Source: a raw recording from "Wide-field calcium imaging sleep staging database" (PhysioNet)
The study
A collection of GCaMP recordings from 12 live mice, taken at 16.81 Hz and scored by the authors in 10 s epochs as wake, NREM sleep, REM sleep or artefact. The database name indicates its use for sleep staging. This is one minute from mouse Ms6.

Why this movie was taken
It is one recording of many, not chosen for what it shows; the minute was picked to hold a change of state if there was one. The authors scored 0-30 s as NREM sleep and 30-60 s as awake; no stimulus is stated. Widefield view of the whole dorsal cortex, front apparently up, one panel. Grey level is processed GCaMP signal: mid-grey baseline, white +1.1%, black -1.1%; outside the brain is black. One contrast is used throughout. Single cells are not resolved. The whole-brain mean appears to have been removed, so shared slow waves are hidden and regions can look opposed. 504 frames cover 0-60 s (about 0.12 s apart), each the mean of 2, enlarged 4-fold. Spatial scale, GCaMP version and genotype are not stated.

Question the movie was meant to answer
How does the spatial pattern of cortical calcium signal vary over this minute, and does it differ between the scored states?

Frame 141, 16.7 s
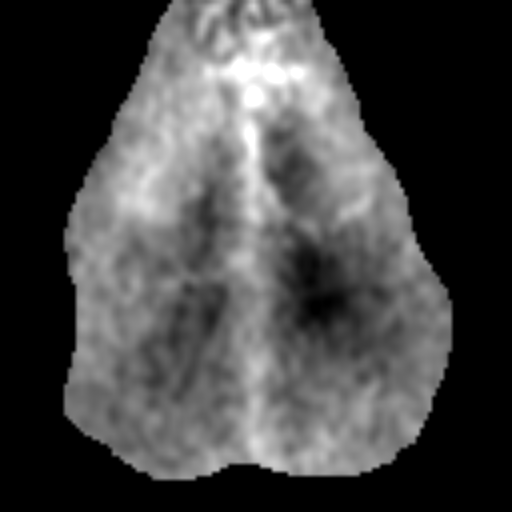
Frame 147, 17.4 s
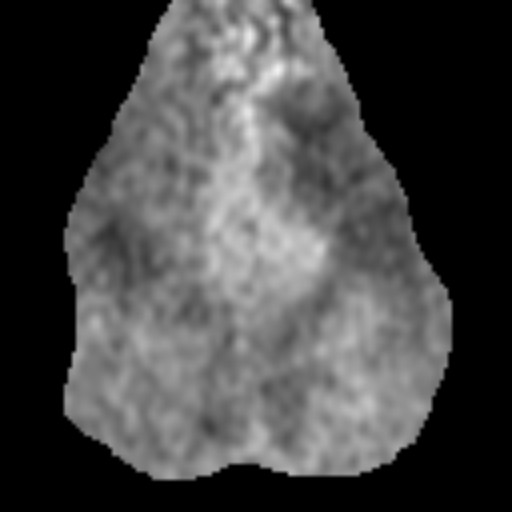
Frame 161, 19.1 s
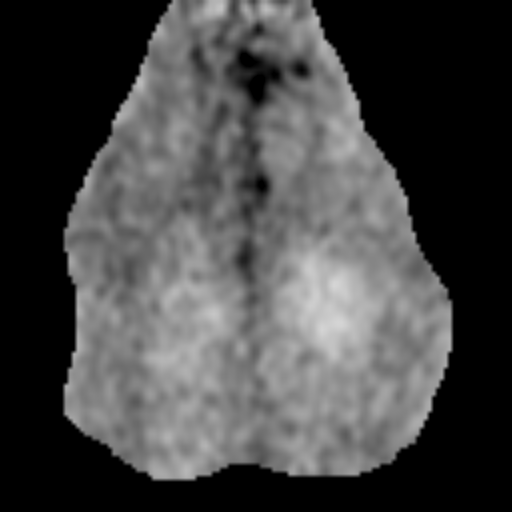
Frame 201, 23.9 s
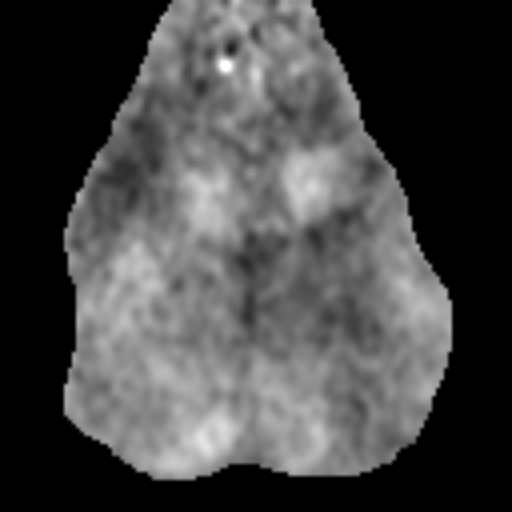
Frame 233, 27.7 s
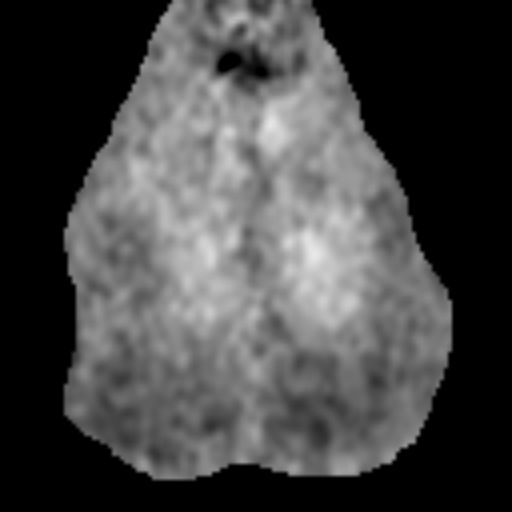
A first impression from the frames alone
One parietal site swings further than its surroundings in both scored states. Seen: this site has deep lows at 16.1-17.3, 17.7, 29.7 and 53.1 s and strong highs at 19.1, 43.1, 50.5 and 57.9-58.1 s, while its mirror partner usually follows more weakly. The 16.1-17.4 s low builds over about a second and ends abruptly. Established: slow waves and down states can be local, and GCaMP rises faster than it decays, which fits slow-in, fast-out. Inference: a strongly coupled local network, perhaps trunk or hindlimb cortex, may make down states in sleep and receive strong drive in wake. Uneven expression, uneven optics or a local vessel could also raise its apparent gain.

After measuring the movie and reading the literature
One cortical patch swings wider, cause unresolved
In four of four one-minute recordings of one mouse, a patch of cortex on the right of the image swings about 1.4 to 1.7 times as far as its left twin, asleep or awake, which looks more like a lasting difference in signal strength than a special sleep event, though the cause could not be tested directly.

The cause cannot be settled from these files: baseline fluorescence, haemodynamic channels and electrodes are missing. What is seen is solid. A medial patch on the image right of mouse Ms6 swings further than its left partner in 4 of 4 movies and 24 of 24 ten-second epochs, by 1.39 to 1.67 times per movie. In the main movie the excess is 1.56 in scored NREM and 1.51 in scored wake against the strict mirror. Neither of two other mice shows it at that image position, but their views are not aligned. This is one animal. The area, perhaps hindlimb or trunk cortex, is inferred from position.

Two listed events need correction. The low near 29.7 s is modest and nearly bilateral. The high at 43.1 s starts in a whole-brain jerk. The slow-in, fast-out shape fits the 17 s low but is not general.

A local network generating sleep down states is a poor main explanation, because the excess is as large in wake. The patch belongs to a bilateral network whose partner moves at zero lag. In 3 of 4 movies its fast covariance with remote cortex copies the partner's, enlarged 1.31 to 1.57 times, with intervals excluding 1. That is what fixed gain predicts, though a truly stronger shared response predicts it too. In the fourth movie, fc2, the test fails (1.06, interval 0.38 to 1.99). Broadband slopes also fall short, and estimates by state scatter widely. One-sided events exist, but were no commoner at the site than at its partner after scaling, 8 against 10.

Stable left-right differences are ordinary here. Asymmetry maps from sleep and wake correlate at 0.75 to 0.81 in three Ms6 movies and 0.61 and 0.92 in the two other mice, but 0.21 in fc2. Many test pairs in the other mice were equally lopsided in both states.

Whole-brain mean removal could exaggerate the ratio and set its polarity, but could not alone make one side larger in a symmetric brain. Frame averaging, enlargement and the choice of minute cannot explain replication in three other recordings. A vessel shape, motion and a noise proxy for brightness do not account for it.

The nearest paper opened, PMC5648115, reports homotopic GCaMP maps after global-signal regression. PMC8291975 reports local hindlimb-cortex arousals in sleep. What is left as new is one mouse's stable site, mainly a caution against reading processed calcium amplitude as local biology. The source paper was not found.

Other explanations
1. Lasting biological asymmetry (coupling, excitability, posture): about 25%. FOR: homotopic network, site-only events, wake high at a jerk. AGAINST: after normalisation site-only events are no commoner than partner-only ones, 8 against 10 over four movies, though most are in fc2 (5 and 7) and counts are small. It can mimic every gain result, so it is not excluded.
2. Local sleep off-periods as the main cause: about 5%. AGAINST: excess as large in wake; kurtosis -0.79 to 0.36. FOR: strongly one-sided lows at 17 s (fc8) and 29.2 s (fc6). Needs electrodes; not testable here.
3. Vessel or haemodynamics: about 5-10%. AGAINST: rounded footprint (half-maximum 384-460 px), ratio holds at 2-4 Hz. FOR: vessel branches darken in fc6 frames 128-129. Haemodynamic channels absent.
4. Low baseline brightness: unlikely by proxy only. Site/partner noise 0.93-0.99; SD against noise asymmetry r -0.07 to 0.22. F0 itself is unavailable.
5. Processing: see below. Whole-brain mean removal can exaggerate the ratio: in simulation subtraction of a large global raised a 1.5-fold gain to SD ratios up to 2.99, regression did not. Site is anticorrelated with the sinus (-0.38 to -0.49). With a symmetric brain it cannot create asymmetry, so it could change size and polarity but not create the left-right difference alone. Averaging two frames, 4-fold enlargement and 8-bit display treat both sides alike and cannot create it. The excerpt was chosen for a state change, and the site for its extremity; replication in 3 of 3 unselected-for-site movies limits that bias.
6. Motion: not the main cause; ratios without jerks 1.66, 1.42, 1.45, 1.64.

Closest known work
NEAREST opened: PMC5648115 (passages). Same: awake and anaesthetised GCaMP6 mice, global-signal regression, 0.4-4 Hz band, homotopic somatosensory/motor maps. Differs: no one-sided amplitude site in the passages read. Left as new: only this mouse's particular stable site.
PMC8291975 (passages): local NREM arousals in hindlimb S1 after nerve injury, not in contralateral EEG. Same: possibly the same area, local sleep events. Differs: LFP, injury, sleep only.
PMC6342525 (passages): somatosensory NREM rhythms under thalamic reticular control. Same: regional sleep. Differs: electrical, no left-right or wake effect.
PMC7758068 (passages): bilateral coherence by state. Differs: vibrissa cortex, LFP and haemodynamics.
PMC7647397 (passages): simulation of illumination, expression, collection and vessels shaping widefield signal. Supports plausibility of uneven signal, not this case.
PMC5604087 (passages): epileptiform events in some GCaMP6 lines, nearly always bilateral, unlike this.
PMC5401891 (one passage) and PMC11116703 (one passage): no match in what was read.

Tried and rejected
Repeated frames and saturation, jerks and the noise proxy for brightness do not explain the excess. Removing the sinus component leaves it (0.325 against 0.213). Site minus its own ring still gives 1.42-1.71. A general slow-fall/fast-rise shape did not hold. Broadband third-region covariance spoke against pure gain; the fast band, with implanted-gain controls, spoke for it in 3 of 4 movies and was uninformative in fc2. My control was imperfect: slopes did not always track SD under simulated subtraction. The site is not the most asymmetric pair: pixels near x96, y45 are more extreme in the other direction. Stable asymmetry is not special to it: 22 of 120 overlapping test pairs in fc8, 43 of 197 in Ms4_fc3 and 75 of 163 in Ms3_fc6 exceed 1.37-fold on the same side in both sleep and wake.

